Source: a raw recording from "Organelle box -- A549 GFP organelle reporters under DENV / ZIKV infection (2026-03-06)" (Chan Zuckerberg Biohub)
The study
Live human A549 lung adenocarcinoma cells, each well carrying one GFP-tagged organelle marker, were imaged in 3D every 6 h on a spinning-disk confocal under dengue virus, Zika virus or uninfected conditions (two uninfected wells). For this marker there are 9 dengue, 9 Zika and 18 uninfected fields.

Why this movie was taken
It is one field of the dengue-infected well C5, part of a collection for comparing organelle reporters with and without infection; it was not chosen for what it shows. Left: GFP-tagged ATP1B3, a plasma membrane marker, as a maximum projection that may not span the whole cell depth, shown with gamma 0.7 and fixed contrast; the brightest parts can saturate. Right: label-free phase, one plane, reconstructed from brightfield. Four frames, at 0, 6, 12 and 18 h after the first; 0.353 µm per pixel. Filming began a few hours after virus was added; exact delay and dose are not given. No channel reports which cells are infected. Cells can move, divide or detach unseen between frames. Bleaching, drift and focus are uncorrected. Fields of one well may overlap and are not independent replicates.

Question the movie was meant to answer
Do the distribution or brightness of ATP1B3-GFP, or the cells' shape, number and arrangement, change over 18 h in the dengue-infected well, and does any change differ from uninfected wells?

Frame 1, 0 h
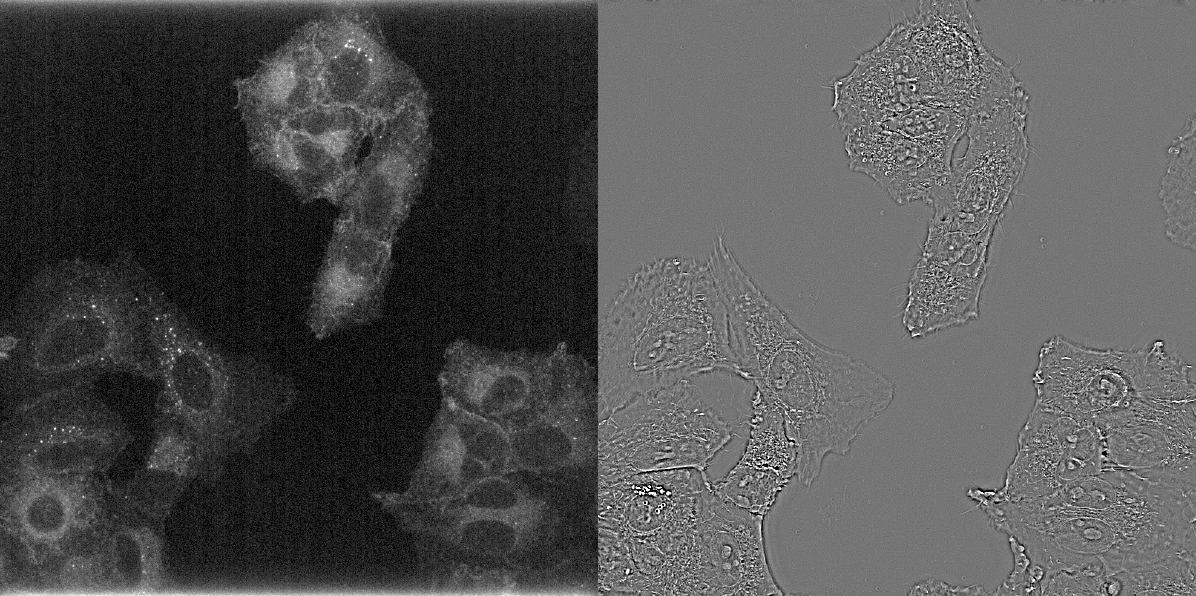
These A549 cells are growing as small epithelial islands with open substrate between them, and each cell sorts ATP1B3-GFP between its surface and internal membranes. ATP1B3 is the β3 subunit of the Na,K-ATPase. In other cells, β subunits fold and are glycosylated in the ER, pair with the catalytic α subunit, and pass through the Golgi to the plasma membrane, where the pump exports sodium and imports potassium; endocytosis returns some of it to endosomes and lysosomes.

The frame fits that route: ATP1B3 lines contacts between neighbours, fills a hazy zone beside or around dark nuclei, probably ER and Golgi, and marks scattered puncta, probably endosomes or lysosomes. Haze over the cell body may also include upper and lower surface membrane flattened into the projection. Cells differ in level, and the widely spread cell at the edge of one island is dim, partly perhaps because it is thin.

Dengue replicates on ER membranes and leaves through the secretory pathway, so infection could alter the reporter's delivery or turnover. For now the cells are flat and attached, with clear nucleoli and thin lamellae, and show no obvious rounding or lysis. A few hours after virus addition, nothing here identifies infected cells; the pattern is a starting point for comparison with uninfected wells.

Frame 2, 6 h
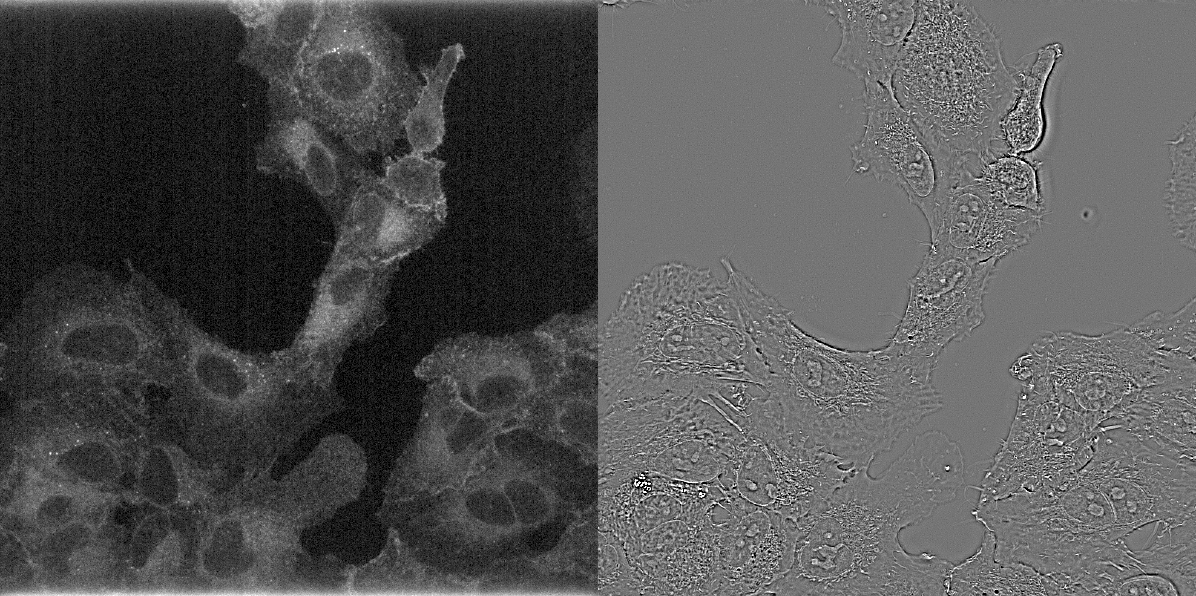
The cells are crawling and spreading, and the separate islands are starting to join. The chain below the upper island now touches the widely spread cell of the neighbouring island, and a smooth concave free edge spans the join, suggesting actomyosin tension. Within that lower island gaps have narrowed, and one cell extends a broad, rounded lamella into open substrate, probably by Rac- and Arp2/3-driven actin assembly. The upper island has loosened instead: its cells have shifted, and two at its edge are compact and phase-dense, one drawn out. They could be recent daughters, retracting cells or early sick cells; no division was caught.

ATP1B3 keeps its layout, lining contacts, including a bright one in the chain, and filling the perinuclear haze. The spread cell shows fewer bright puncta, now mostly on the side of its nucleus facing the join; endosomes may have moved or emptied, but focus or bleaching could contribute. Motility and contact formation are ordinary A549 behaviour, so nothing here is specific to dengue.

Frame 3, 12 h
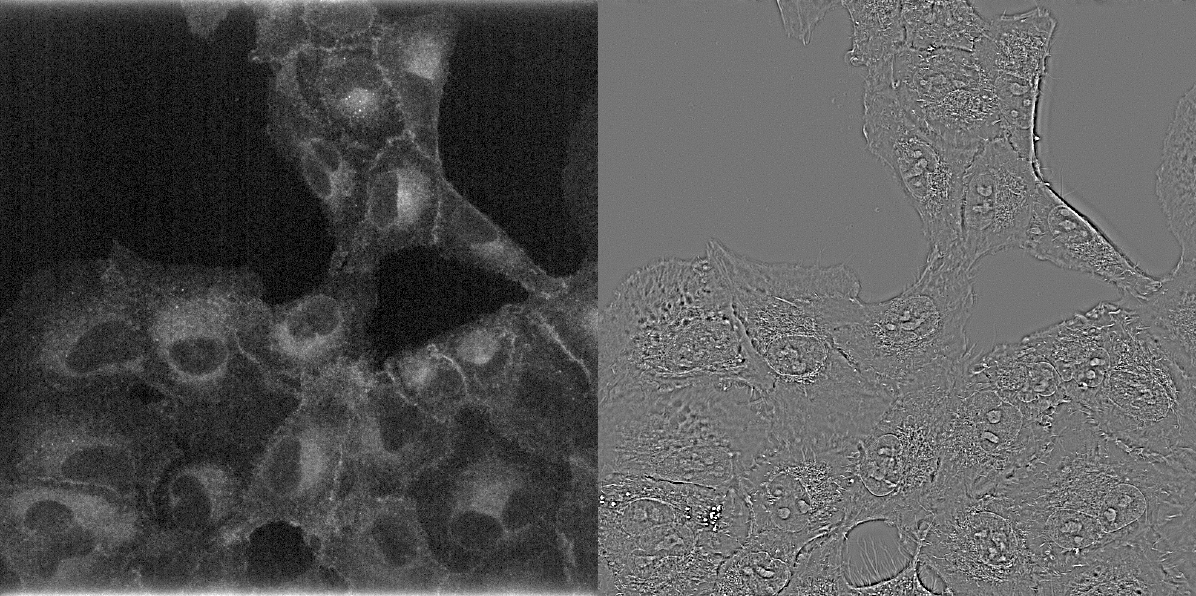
The three islands have joined into one connected sheet, because cells crawled into the channel between the two lower islands and formed junctions where they met; open substrate still flanks the upper island. Thin ATP1B3 lines now mark borders in the former gap and outline more cells of the upper island, as expected where two plasma membranes are apposed. A stretched cell bridges the upper island to its neighbour, enclosing a triangular opening of about 1200 µm². A smaller hole persists in the lower sheet, its rounded edge probably under actomyosin tension, with fine fibres crossing it.

The compact cells at the upper island's edge are no longer seen and flat cells occupy that area; they may have respread, which would argue against early death, but identities cannot be traced across 6 h.

More cells of the lower islands now gather ATP1B3 into a denser patch on one side of the nucleus, probably Golgi and nearby ER, as several upper-island cells already did at 0 and 6 h; bright puncta are sparser again. Crowding could thicken and polarise these cells; dengue-altered secretory traffic is another possibility. Uninfected fields also hold such patches and lose bright puncta by this time, so neither feature by itself points to infection.

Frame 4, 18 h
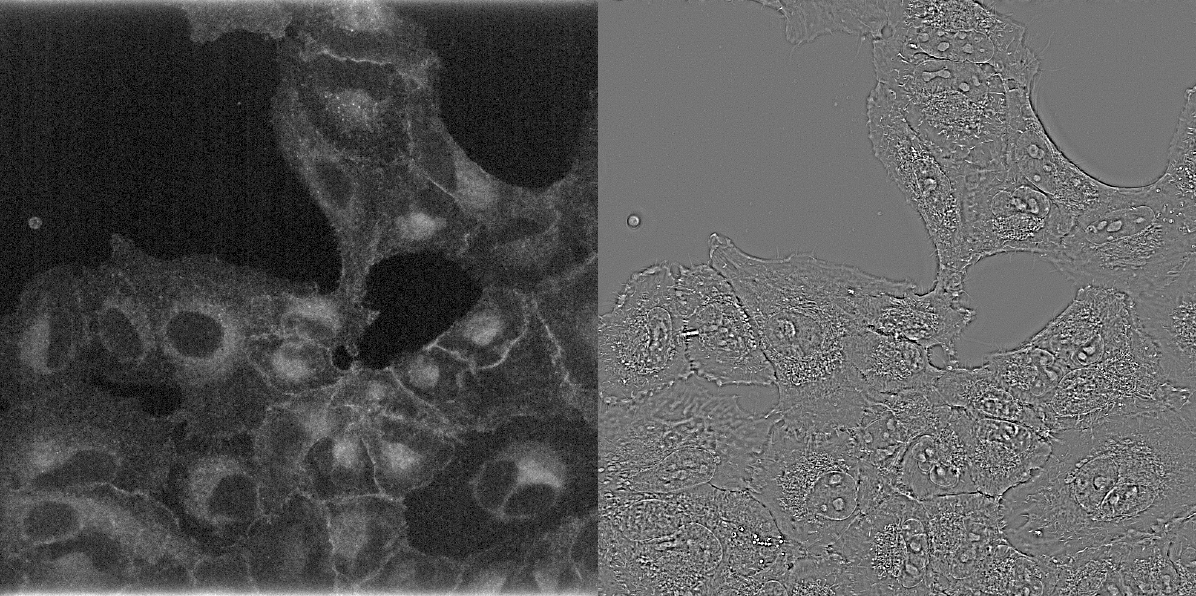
The cells pack more tightly, and at least one has probably just divided. Among the wide cells far from the junction, two cells with smaller nuclei occupy the place of one broad cell with a single large nucleus at 12 h; a short, dense rod about 6 µm long crosses their shared border, as a midbody does late in cytokinesis. Beside this pair a slit of bare substrate has widened from roughly 35 to 170 µm², perhaps because the mother cell rounded up and its daughters have not fully respread.

Elsewhere closure continues. The hole in the lower sheet is covered, the stretched bridge is a broad band of spread cells, and the triangular opening is slightly smaller and rounded, with concave edges that fit actomyosin tension and a small pocket pinched off at its corner. Smaller cells crowd below it, and two sit where one larger cell was seen beside the junction; division or inward migration could explain these.

ATP1B3 marks sharper, more continuous borders there, as closely apposed membranes would, while many small cells hold a compact juxtanuclear patch, probably Golgi with nearby ER. Larger cells keep a broader haze or crescent, so cell shape may explain much of the difference.

Widespread rounding or lysis is still absent. Uninfected fields also merge, open and close gaps, and hold juxtanuclear patches, so ordinary growth and motility could account for these changes.

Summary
Each A549 cell makes ATP1B3, the Na,K-ATPase β3 subunit. β subunits are known to pair with α in the ER, which only assembled complexes leave (PMC8192048), and pass through the Golgi to the surface, where the pump maintains sodium and potassium gradients; endocytosis recycles or degrades them. The reporter fits this route, marking contacts, perinuclear haze or patches, and puncta.

At 0 h the cells formed separate islands. By 6 h they had spread and begun joining, with a broad lamella entering open substrate; two compact cells lay at the upper island's edge. By 12 h the islands were connected, new ATP1B3-lined borders occupied the former gap, and a stretched cell bridged to the neighbouring cells. By 18 h cells had covered the lower hole, broadened the bridge and crowded below the remaining opening. One pair, still joined by a rod that fits a midbody, points to division between 12 and 18 h, and a slit of substrate widened beside it. Bright puncta became steadily sparser after 0 h, while juxtanuclear patches, present in some cells from the start, appeared in more lower-island cells. Surface area facing open substrate was thus partly exchanged for cell–cell contact.

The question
Partly. Arrangement clearly changes: cells cover about 50, 62, 72 and 79% of the field at 0, 6, 12 and 18 h. Number probably rises, with one likely division and possible immigration. Shapes vary, without widespread rounding or lysis; this does not argue against infection, since A549 cells infected with dengue 2 looked like mock cells at 28 h (PMC3966871). ATP1B3 shifts from bright puncta towards clearer borders, and compact patches become more conspicuous in the lower islands, although strong patches are no denser per cell area at 18 h than at 0 h.

Four uninfected fields from two wells also merge and close gaps, hold juxtanuclear patches (0.6 to 4 strong ones per 10,000 µm² at 18 h, against about 3 here) and lose bright puncta, though less steeply. These changes are therefore not specific to the dengue well. One possible difference is brightness: typical ATP1B3 signal over the cells ends within roughly 12% of its start here and in a second dengue field, but rises by about 10 to 50% in the uninfected fields. With one dengue well, unidentified infected cells and different cell densities, this is a lead, not an infection effect; bleaching, focus and projection depth also limit it.

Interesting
1. ATP1B3 signal stays roughly flat in two dengue fields while it rises in four uninfected ones. Dengue 2 halved ATP1B3 in the nuclear extract of A549 cells at 28 h (PMC3966871), so reduced supply is possible, but well or density differences could suffice. Confidence is low. Test with more wells, density matching and dengue NS3 or E staining.

2. Two cells beside the widening slit at 18 h share a short rod across their border, where one large-nucleus cell lay at 12 h. A midbody is likely; that mitotic rounding opened the slit is a guess. Test with tubulin and DNA labels and minute-scale imaging.

3. The openings acquire smooth, concave edges (12 and 18 h), and the lower hole is covered by 18 h. In other epithelia concave edges favour purse-string closure (PMC12527913); here tension is a guess, and lamellar crawling could suffice. Test with F-actin and myosin imaging, laser cuts, and Rac or myosin inhibition.

4. A broad cell of the lower island that the bridge reaches appears to hold two nuclei pressed together at 6 and 12 h, and at 18 h an ATP1B3 patch is wedged against both. At 0 h two nuclei already lie there with no ATP1B3 border between them, so it was probably binucleate before filming, from failed cytokinesis or fusion. Confidence is moderate. Uninfected fields also contain cells with lobed or multiple nuclei. Test with DNA and membrane labels.

